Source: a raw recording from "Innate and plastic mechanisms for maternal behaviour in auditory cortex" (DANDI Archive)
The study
Mouse pups away from the nest emit ultrasonic distress calls, and virgin females co-housed with a mother and litter can learn to retrieve them. The authors imaged calcium in excitatory or inhibitory neurons of female auditory cortex during tones, pup calls and tempo-morphed calls, to ask how much sensitivity to calls is innate and how experience and oxytocin shape it.

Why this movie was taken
It is one of many recordings in the collection, not chosen for what it shows. Mouse NV115 (C57BL/6), a co-housed virgin, was imaged in vivo when she had just begun to retrieve. Pup calls with changed intervals between syllables were played; the label names p26, listed as a prototype call, and probably three morph lengths. Sound times are not stored. One grey two-photon panel shows a calcium indicator (type not recorded) in excitatory neurons, brighter as calcium rises. The clip is raw frames 649-882 of 1220, 232 frames over 0-59.14 s, about 3.9 frames/s, with a 3-frame (0.8 s) running mean, light smoothing, fixed contrast and gamma 0.7. There is no motion or bleaching correction, so movement or focus shifts can also change brightness. Scale not recorded; orientation may be rotated or mirrored.

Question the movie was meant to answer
Do excitatory neurons in auditory cortex change their calcium signal while tempo-morphed pup calls are played, and if so which cells and when?

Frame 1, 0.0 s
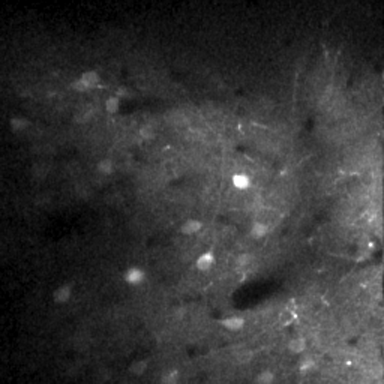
Excitatory neurons of the auditory cortex, most likely pyramidal cells of the upper layers, receive sound-driven input from thalamus and neighbouring cortex. When one fires, voltage-gated channels admit calcium, the indicator binds it and the soma brightens; pumps and buffers clear it, and after a strong burst the signal can take several seconds to fall. Such firing is sparse in waking auditory cortex: in rats, fewer than 5% of neurons fire strongly to a sound at any instant (PMC2214813). The experiment asks which cells respond as pup calls are slowed or sped up, in a female who has only just begun retrieving.

About a dozen or more labelled somata are scattered through a faint neuropil of dendrites and axons. One neuron shows pyramidal form: a rounded soma tapering into a long, thin process, probably its apical dendrite, with a paler interior that suggests indicator kept out of the nucleus. Fine bright segments and puncta are neurites crossing the plane, and the unlabelled elongated gap beside the cells is probably a blood vessel.

Most somata are dim, consistent with low resting calcium. One is saturated. In two other recordings of this same field it rises from dim to saturated and falls again, so it is probably in the middle of a large burst, not permanently overloaded; a single frame cannot show this.

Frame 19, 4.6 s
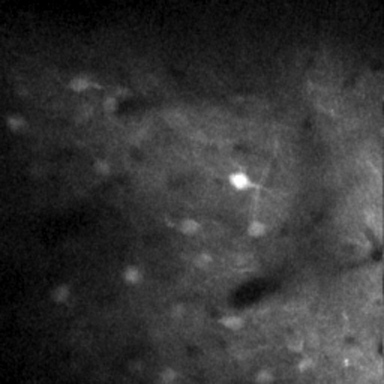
Several excitatory neurons change their calcium while the tissue holds still, so these changes mostly report firing. Until about 4 s the vessels and capillaries move by less than a tenth of a soma width. The neuron below the saturated cell gives the first clear transient: its soma brightens by more than half between 1.8 and 2.6 s with a dendrite rising from it, then falls halfway back in about 1 s, as calcium enters with spikes and is then cleared.

The saturated cell is slowly dimming until 3.3 s, then brightens again by 4.1 s as several dendrites light up around it. Spikes spreading back into the dendrites would fill them together with the soma, so this is probably a second burst on top of an earlier one.

The pyramidal soma with the thin process and the small round cell left of the vessel fade steadily from the first frame, which suits calcium clearing after bursts that began before the clip. From 4.1 s the tissue shifts sideways by about a fifth of a soma width, so the sharper dimming and blur of the last frames is partly movement. Fine neurites near the vessel also fade, probably activity ending in cells outside the plane.

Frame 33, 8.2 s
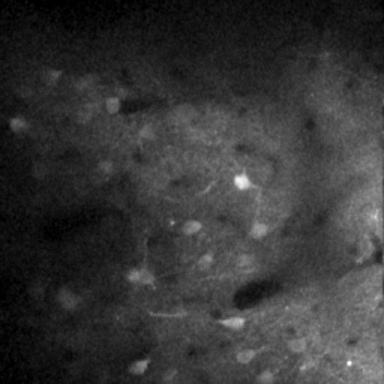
A fresh set of excitatory neurons takes up calcium one after another as the brief tissue shift ends. Between 5.1 and 6.7 s the pyramidal cell against the small round neuron left of the vessel more than doubles its soma signal, and its apical and basal dendrites appear. Its onset overlaps the end of the shift, so focus could add to it, but it brightens again from about 8 s with the tissue nearly still, which fits repeated firing.

At the edge of the tissue below, another soma rises about fourfold between 6.4 and 7.4 s, with the fast rise and slower fall of a calcium transient. From 7.4 s the flat soma at the end of the vessel brightens too, in step with a long thin neurite pointing at it. This is probably that cell's own dendrite, filled with calcium by its spikes.

The once-saturated neuron dims gradually and keeps its stubby dendrite bases, as expected while pumps clear a large calcium load. Vessels, capillaries and resting somata keep their outlines through these changes, so the plane is cutting the same cells throughout.

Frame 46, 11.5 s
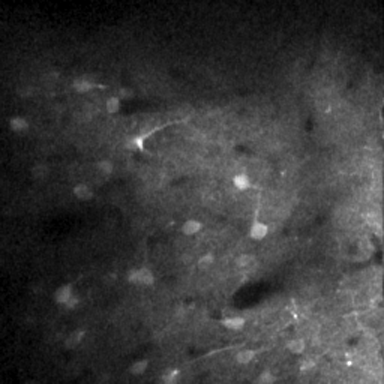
An excitatory neuron in the upper tissue fires the strongest burst of this interval. Its soma, dim until 9.5 s, brightens more than threefold by 11.0 s, and a long tapering dendrite lights up with it and peaks at nearly the same moment. Spikes spreading back from the soma would load both together; in visual cortex, somatic and dendritic calcium events are strongly coupled in this way (PMC6974354). The cell was faintly visible in the same place before, so it did not enter from another depth.

A neuron at the tissue's outer left about doubles between 9.7 and 11.0 s and shows short dendrites. The neuron below the saturated cell also rises in steps, at about 10.0 s and again toward 11.5 s, its soma and dendrite brightening together.

Neurites below the vessel light up over the same seconds without any soma in view, probably dendrites or axons of active cells above or below the plane. The vessels and the oval soma hold their positions to within about a tenth of a soma width. Several neurons thus fire within 2 s, which shared input could cause, but without sound times they cannot be tied to a call.

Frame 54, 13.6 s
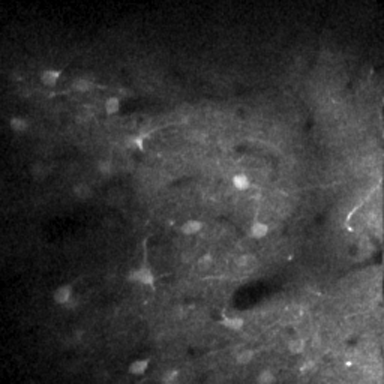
More excitatory neurons join in, each on its own schedule, while earlier ones clear their calcium. A soma in the far upper tissue brightens almost threefold between 11.5 and 13.3 s, and the neuron at the tissue's lower edge fires a second time, peaking near 12.8 s. The pyramidal neuron left of the vessel begins another rise at 12.8 s, with its apical dendrite and short basal dendrites visible by 13.3 s; calcium carried in by back-propagating spikes would fill them with the soma.

The candidate below the saturated cell peaks at 12.0 s and loses half its rise in about 1.3 s, its dendrite fading with it. This is a plausible calcium transient. The upper neuron's soma and long process also fade, the process faster, as expected because a thin dendrite has more membrane per volume through which to pump calcium out.

From 12.5 to 13.3 s a curved dendrite with a bright spot at its end lights up across the vessel, and fine processes brighten at the vessel's end. Their parent cells are not identifiable, so they are probably active neurites of neurons out of the plane. The capillary pattern barely moves, which argues against a change of depth.

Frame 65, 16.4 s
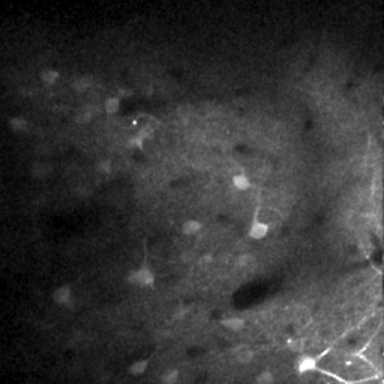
At least two excitatory neurons fire strongly, at separate times. From about 14.4 s a neuron in the tissue beyond the vessel lights up; by 15.4 s its soma and several branching dendrites are very bright, the soma peaks near 15.9 s and is still close to that at 16.4 s. Calcium entering through voltage-gated channels as spikes spread back into dendrites could fill soma and arbor together, and the strength of the signal suggests many spikes.

The neuron below the once-saturated cell dims slightly, then brightens abruptly between 15.9 and 16.4 s. Its dendrite and a thin looping process light up with it, while its centre stays paler, as expected if the indicator is excluded from the nucleus. The oval neighbour does not brighten and the vessels and capillaries stay almost motionless, so a focus change is very unlikely.

The curved dendrite across the vessel has faded within about 1 s, a pace that fits calcium clearance. The once-saturated neuron keeps dimming and has lost much of its early signal, so its saturation was a large calcium load, not simply strong expression. Without sound times, no response can be assigned to a call.

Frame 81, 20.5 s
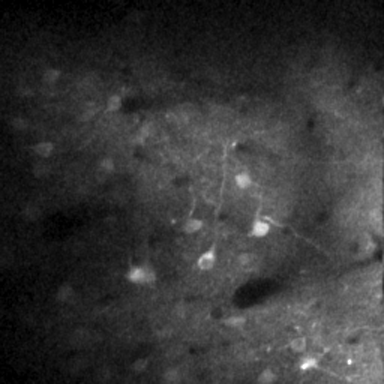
One neuron passes through a clear calcium transient while two others begin. The cell below the once-saturated soma peaks at about 17.2 s, its soma and apical dendrite brightening together. It then falls slowly, taking nearly 4 s to lose half its rise, which fits clearance of a large calcium load. The branching neuron beyond the vessel loses its dendritic signal by 18.4 s and keeps a bright soma; dendritic calcium events are known to decay faster than somatic ones (PMC6974354). The tissue is almost motionless until about 19.7 s, so neither decay is a focus effect.

The small round neuron left of the vessel more than doubles between 18.4 and 20.0 s, before any movement, and is probably firing. Between 20.0 and 20.5 s the previously dim pyramidal soma nearby brightens as a ring around a darker centre, probably its nucleus, and a long apical dendrite becomes visible, which suggests a new burst.

At the same time processes appear at the oval neighbour and on the cell below the once-saturated soma, and the tissue starts to slide sideways. Shared input could drive them together, and movement could exaggerate it. Across the interval, onsets are staggered more than synchronous; any link to calls remains unknown.

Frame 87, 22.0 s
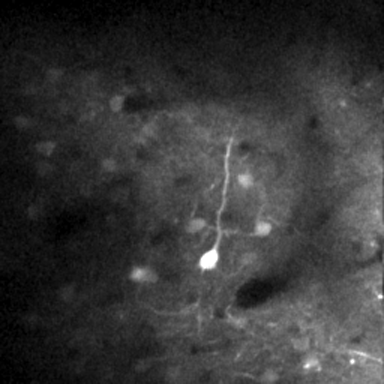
The pyramidal neuron left of the vessel continues the burst that began near 20 s, with calcium building across repeated spikes faster than pumps and buffers remove it. Its soma rises until the display saturates at about 22 s, and its apical dendrite strengthens along with it and is brightest at 22.0 s, as expected if spikes spread back from the soma. The pale centre fills in by 22.0 s. This could be signal above and below the nucleus saturating the display, so it does not show indicator inside it.

From 21.5 s, short side branches, probably oblique dendrites, emerge from the apical trunk toward the two neighbours; overlap here does not show synaptic contact. They join a trunk that is brightening, so calcium spreading into the arbor explains them well. The oval neighbour's fine process is brightest near 21 s, and curved neurites light up below the vessel by 22 s.

The whole tissue slides sideways through this interval, by about a fifth of a soma width, so some faint neurites may be entering or leaving the plane. That is too little to turn a dim soma into a saturated one. No neighbouring soma brightens comparably, so firing still looks sparse.

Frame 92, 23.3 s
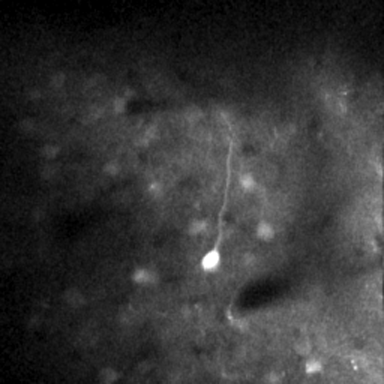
The pyramidal neuron left of the vessel still carries a strong calcium signal while the cortex slides beneath the objective. Its soma stays saturated, so a modest fall in calcium would be hidden there. Its apical trunk, brightest at 22.0 s, has lost most of its signal by 23.3 s, and the side branches fade by 22.8 to 23.0 s. Thin dendrites clear calcium faster than a soma because they have more membrane per volume, so the end of the burst probably explains much of this.

Movement contributes too. Vessels and somata shift together, by up to a fifth of a soma width in this interval, and the capillary pattern departs from its earlier form more than at any time so far, which suggests a small change of depth. A curved distal stretch of the same dendrite emerges by 23.3 s while its trunk dims, and the neighbours' fine processes blur, as expected if the plane is moving along a tilted dendrite.

A compact spot with a soft halo appears to the left at 22.8 s and about doubles by 23.0 s. It sits on a faint soma visible in the same place earlier, so it is probably a weak burst in that neuron, though the depth change could exaggerate it.

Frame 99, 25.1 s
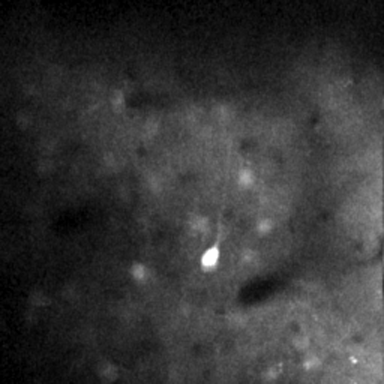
The cortex moves abruptly in this interval, so displacement explains many of the changes while the pyramidal neuron stays loaded with calcium. From 23.6 to 24.1 s an oblique dendrite emerges from the base of its apical trunk and curves toward its neighbour, as another process appears higher up. The tissue is nearly still just then, so calcium in these branches may contribute, although the plane has probably already changed depth.

Between 24.6 and 25.1 s vessels and somata jump together by more than a quarter of a soma width. The branches, most of the trunk and the puncta at the vessel's end fade with the jump, and the oval cell takes on a double outline, all of which fit a different depth. Clearance in thin dendrites may add to the fading, but it would not move the somata. The paler band across the pyramidal soma at 24.8 s is probably motion mixed by frame averaging, not a calcium event.

The pyramidal soma otherwise stays saturated, which hides any decay. The same cell was dim before 20 s and brightened through its ring-shaped cytoplasm first, so several seconds at this level fit sustained firing or slow clearance of a large load. No neighbour shows a convincing new transient.

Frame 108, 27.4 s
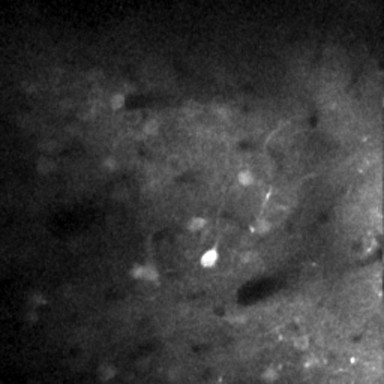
The cortex settles after its jump, and calcium signals return in several neurites and at least one neuron. The tissue still shifts slightly until about 26.2 s, then is almost motionless to 27.4 s. From 25.9 to 27.1 s the pyramidal cell beside the round neuron at the left rises by about three quarters and shows its apical dendrite, as it did near 6 and 14 s. A new burst fits this, but its onset coincides with the end of the movement, so the plane returning to this cell could account for part of it.

Between 26.1 and 26.6 s a bright dendrite segment appears above the neuron nearer the vessel, with a spot at that neuron's edge and a curved process farther up. All three keep brightening after the tissue is still, which favours calcium. That neuron's soma stays dim, so the process probably belongs to another cell whose soma lies outside the plane. In another recording of this field the same segment, spot and curve light up together, again beside a dim soma.

The pyramidal soma left of the vessel begins to come off saturation while its trunk stays faint, as expected if its calcium is now being cleared.

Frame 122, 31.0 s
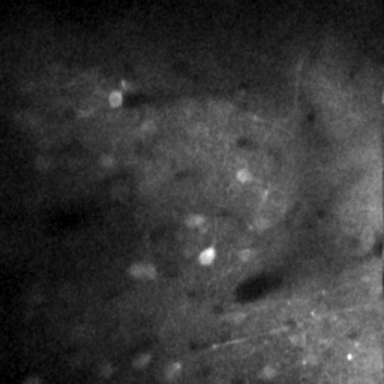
A previously dim excitatory neuron in the upper tissue, at the end of another elongated unlabelled gap that is probably a vessel, gives a clear calcium transient. Its soma more than doubles between 27.9 and 29.2 s, then falls over several seconds, losing half its rise in about 2.6 s. Fast calcium entry during spiking followed by slower clearance gives this shape, and nearby somata do not brighten with it. The paler centre that appears as it dims fits indicator kept out of the nucleus, and a small process beside it by 30.5 s may be its own dendrite.

The bright dendrite segment near the vessel peaks near 27.9 s, dims and peaks again near 30.0 s, while the soma beside it stays dim: two bursts, probably in a cell outside the plane. The neuron at the tissue's lower edge gives a small transient near 30.2 s. A long straight neurite emerges below the lower vessel from 29.7 s and another process in the upper tissue.

The pyramidal soma has been leaving saturation steadily, as calcium clears. Sideways shifts of about a quarter of a soma width at 30.2 to 31.2 s may alter the fine neurites, but are too small to explain these somata.

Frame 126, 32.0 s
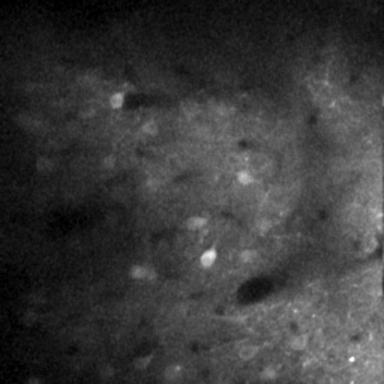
The cortex slides back after a small sideways shift, and no soma begins a convincing calcium transient. The long straight neurite below the lower vessel fades by 31.5 s, along with the dendrite segment near the vessel; calcium clearance and the shift, about a fifth of a soma width, could both contribute. From 31.7 to 32.0 s, fine neurites and puncta appear beyond the vessel and in the far upper tissue, and a soma with a paler centre becomes clearer below.

The pyramidal soma left of the vessel keeps losing signal at the same gradual pace as before and during the shift. A smooth fall across movement is what clearance of a large calcium load predicts; a change of focus would have produced a step. Its trunk base looks slightly clearer, which may be focus.

The upper neuron beside the other vessel stays fairly bright as its own transient decays, and its small adjoining process fades sooner. A thin dendrite clears calcium faster than a soma, so that order still suits a process belonging to this cell, though the shift may have helped.

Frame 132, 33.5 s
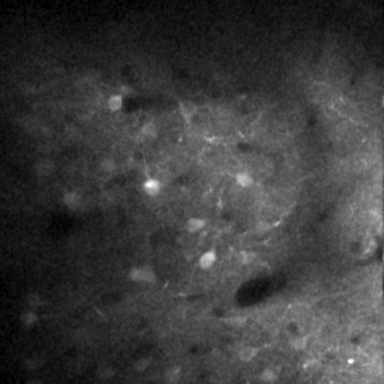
A neuron below the upper vessel fires a strong burst while fine neurites light up across much of the field. The soma starts to rise at 31.7 s, with a diffuse haze at 32.0 s, and more than triples by 33.5 s, when a thin process, probably its apical dendrite, is visible as well. Repeated spikes loading soma and dendrite would do this. The same cell was faintly visible in this place before and gave a weak rise near 23 s, and its neighbours do not sharpen with it, so the plane moving onto it explains little.

Over the same interval a triangular dendrite base appears beside the upper vessel from 32.8 s, branched neurites emerge among the central somata, and the whole neuropil brightens by about a tenth, peaking near 33.3 s. Even the usually steady oval cell rises by about a fifth. Many axons and dendrites active together suggest a shared input to this patch of cortex, which a sound, an arousal change or a movement could provide.

The tissue slides back by less than a fifth of a soma width, which may reveal some neurites. The pyramidal soma left of the lower vessel goes on dimming gradually, as calcium clears.

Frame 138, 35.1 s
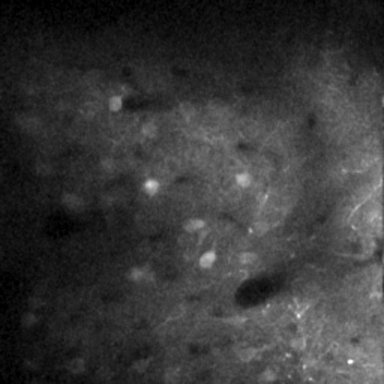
The neuron below the upper vessel passes its peak and starts to clear calcium, and a new group of neurites becomes active. Its soma is brightest near 33.8 s and then falls, while its apical dendrite fades first, by about 34.3 s. Faster clearance from a thin dendrite produces that order. The tissue moves by less than a tenth of a soma width, so the plane did not slide through the cell.

The neurites that lit up among the central somata near 33 s fade over the same second or two, and the neuropil glow falls with them, as expected when a brief shared input ends.

From 34.6 s, puncta emerge beyond the lower vessel and become a V of fine processes meeting at a bright spot by 35.1 s, perhaps a dendritic branch point; a long neurite lights up in the far tissue, and the dendrite segment beside the dim soma near the vessel returns. These are probably active neurites of cells outside the plane. A capillary between the central somata shows more clearly as the neuropil dims, so small focus changes cannot be wholly excluded.

The pyramidal soma left of the vessel continues its slow decline.

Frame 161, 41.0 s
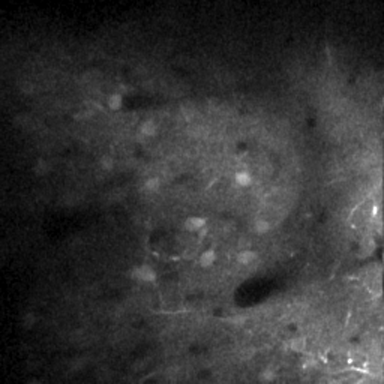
The neuron below the upper vessel clears its calcium after its burst. Its soma is still bright at 36.1 s, fades by 38.9 s and returns to a faint patch in the same place; it loses half its rise in about 2.3 s, a smooth fall that fits indicator decay. The tissue moves by only a tenth of a soma width across the whole interval, so focus explains little.

Near 36 s the dendrite segment, spot and curved process beside the vessel light up together for a third time, again with the adjacent soma dim, and fade by 38 s. They are probably parts of one neurite whose cell lies outside the plane.

The neuron below the once-saturated cell then fires: its soma rises by about half between 37.6 and 38.7 s and is back near baseline by 41.0 s. The oval cell rises by about a third at the same time, the leftmost pyramidal neuron doubles by 39.4 s with its dendrites, and the neuropil brightens, so these cells probably shared an input. By 41.0 s puncta around an unlabelled round gap and a neurite below become visible.

The pyramidal soma left of the lower vessel dims gradually, with no new burst evident.

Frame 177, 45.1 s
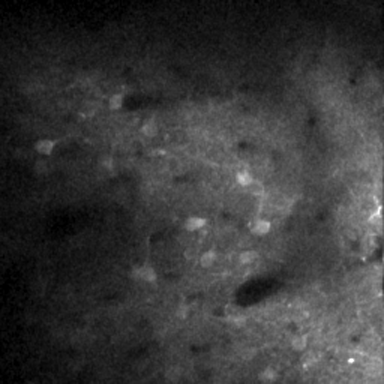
The excitatory neuron below the once-saturated cell begins another calcium transient as several other cells and many neurites become active. Its soma stays dim until 44.3 s, then brightens by 45.1 s along with a dendrite that rises and bends toward the cell above. Spikes spreading back into the dendrite would fill both, as in its earlier bursts near 17 and 39 s. The tissue moves by less than a tenth of a soma width here, so a depth change is unlikely.

Others join in the same step: the oval neighbour starts to brighten modestly, a dendrite lights up above the leftmost pyramidal soma, and a branched process in the far tissue and a long upper neurite appear as the neuropil brightens. Firing together like this suggests shared input.

A faint soma at the tissue's outer left is earlier and separate. It rises almost fourfold between 43.3 and 44.5 s and shows a short process, then begins to fall, a clear transient in a cell that had been quiet since about 23 s.

Earlier, neurites beyond the lower vessel fade over about 2 s, consistent with calcium clearance.

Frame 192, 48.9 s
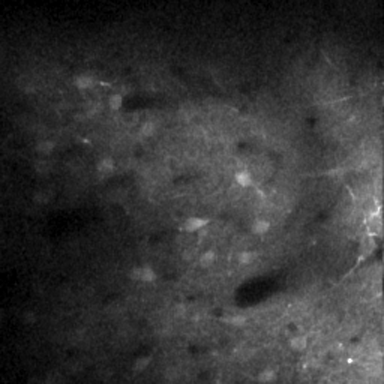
The shared activity peaks and then separates into individual decays. The neuron below the once-saturated cell is brightest near 45.6 s at almost double its resting signal and loses half that rise in about 1 s, its soma dimming on through 48.9 s. The leftmost pyramidal neuron nearly doubles by 45.8 s with its dendrite, the oval cell rises by about a quarter, the flat soma at the vessel's end brightens slightly, and the neuropil peaks at the same time. Several cells and many neurites active within half a second point to common input, either sound or an internal change of state.

The once-saturated cell lights up its own oblique process, clearest near 47.1 to 47.6 s, while its soma hardly changes. Part of the bend that seemed to belong to the neuron below may therefore be this dendrite, perhaps carrying local calcium entry or overlapping another cell's neurite.

Later events are staggered: the neuron at the tissue's lower edge gives a small transient near 47.9 s, and a soma beside the upper vessel rises by about three quarters to 48.4 s with a bright short process. The tissue stays still to within a tenth of a soma width, so these are probably activity.

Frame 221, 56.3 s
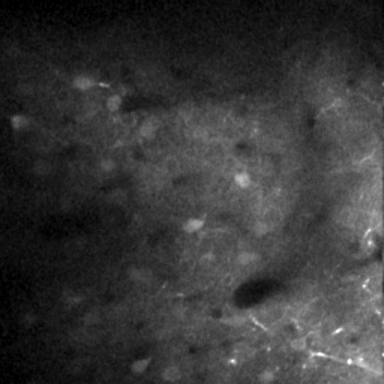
Many neurites fire together, and then one excitatory neuron gives a clear calcium transient of its own. Neurites among the central somata and beyond the vessel light up together at 50.2 s and are mostly gone by 51.5 s, with a small rise in the oval cell and in the neuropil. The tissue is nearly motionless, so brief shared input to this patch is the likeliest cause, from a sound or from a change of internal state.

The neuron at the tissue's lower edge, beyond the blunt end of the lower vessel, starts to rise at 51.2 s and is almost fourfold brighter by 52.5 s, with a long apical dendrite running toward the vessel. The dendrite is reduced to a stub by 53.8 s, while the soma loses half its rise in about 2.3 s and fades through 56.3 s. Spikes spreading back into the dendrite, then faster clearance there, would produce that order. It has fired before in this clip, near 7, 13 and 30 s, at irregular intervals.

Beaded neurites below the vessel light up around 55.0 to 56.3 s, and a soma at the tissue's outer edge rises from about 55 s and is still climbing. Any link to calls stays unknown.

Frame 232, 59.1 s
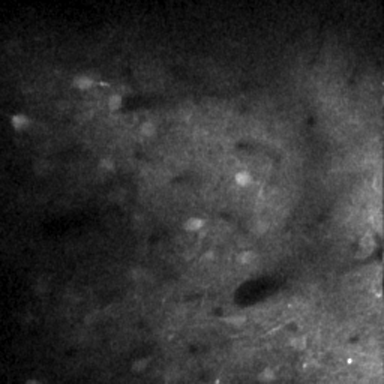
Calcium clears from the beaded dendrites while a soma at the tissue's outer edge completes a transient. The beaded neurites below the lower vessel fade from 56.8 s and are mostly gone by 57.9 s, a pace that suits clearance after brief activity. Fine straight neurites and a wedge-shaped soma remain visible there.

The outer soma keeps brightening to about 57.6 s, more than five times its signal of three seconds before, then begins to fall. A rise this slow suggests spikes spread over 2 to 3 s instead of one burst. A short neurite beside the once-saturated central soma is clearest near 58.1 s and dims by 59.1 s; local calcium entry or a passing neurite of another cell could explain it. The oval cell shows one more small rise at about the same time, and the once-saturated soma stays steady.

A curved capillary above that soma looks slightly clearer at the end, when the tissue shifts by about a tenth of a soma width, so a slight focus change is possible. The clip ends with many staggered transients in single cells and a few moments of shared activity, none attributable to a call or its tempo without sound times.

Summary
Excitatory neurons of auditory cortex admit calcium when they spike, and pumps and buffers then clear it; inhibition normally keeps such firing sparse. Here more than a dozen neurons brighten at staggered times, each rising within about 1 to 3 s and then falling over seconds, often with their own dendrites. The cell below the initially saturated soma fires repeatedly, most strongly at 17.2 s and again near 2.6, 12.0, 38.7 and 45.6 s. A neuron in the upper tissue fires at 11.0 s, the branching neuron beyond the lower vessel at 15.9 s, the cell beside the upper vessel at 29.2 s, the one below that vessel at 33.8 s, and a cell at the tissue's lower edge at 52.5 s, among others. The pyramidal neuron left of the lower vessel is dim until 20 s, saturated by 22 s and then decays for more than 20 s. The initially saturated soma also decays, over the first 20 s.

Fine neurites, the neuropil and some somata brighten together near 33, 39, 45.6 and 50 s, which suggests shared input. Real movement is limited to about 4-6 s, 20-26 s and 28-33 s, at most about 0.4 of a soma width sideways, with a probable small depth change at 22-26 s. Otherwise vessels and capillaries hold still, so most appearing and fading dendrites report calcium.

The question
Partly. Excitatory neurons clearly change their calcium signal, and the times above say which and when. The same cells also rise and fall, in the same places, in two other recordings of this field, which supports activity over focus. Some somata hardly change, so this is not a general brightening. The movie cannot show that calls drove these events or that tempo mattered: sound times are missing, and spontaneous or movement-related firing would look the same. The clearest transients begin when the tissue is still, but the pyramidal neuron's rise at 20 s coincides with the start of a shift, so it may be linked to the animal moving.

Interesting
1. The pyramidal neuron left of the lower vessel falls with a time constant of about 7 s after 28 s, against 3 to 5 s for several other cells. It may keep firing, or clear a large, heavily buffered load slowly. I am confident this is activity; saturation hides its peak. Unsaturated imaging with targeted electrical recording would test it.

2. The cell below the initially saturated soma fires at least five times at irregular intervals, with very different sizes. It may prefer one sound, or fire spontaneously. I am confident of the events, not of their cause. Many timed repeats of each morph, with silent trials, would separate these.

3. A dendrite segment above that same cell is bright at about 28, 30 and 36 s while the soma is dim, together with a spot and a curved process. The same set lights up in another recording of this field, so it is probably a neurite of a neuron outside the plane, not focus or local calcium entry. My confidence is moderate. Fast volumetric imaging with a calcium-independent structural marker would trace it to its soma.

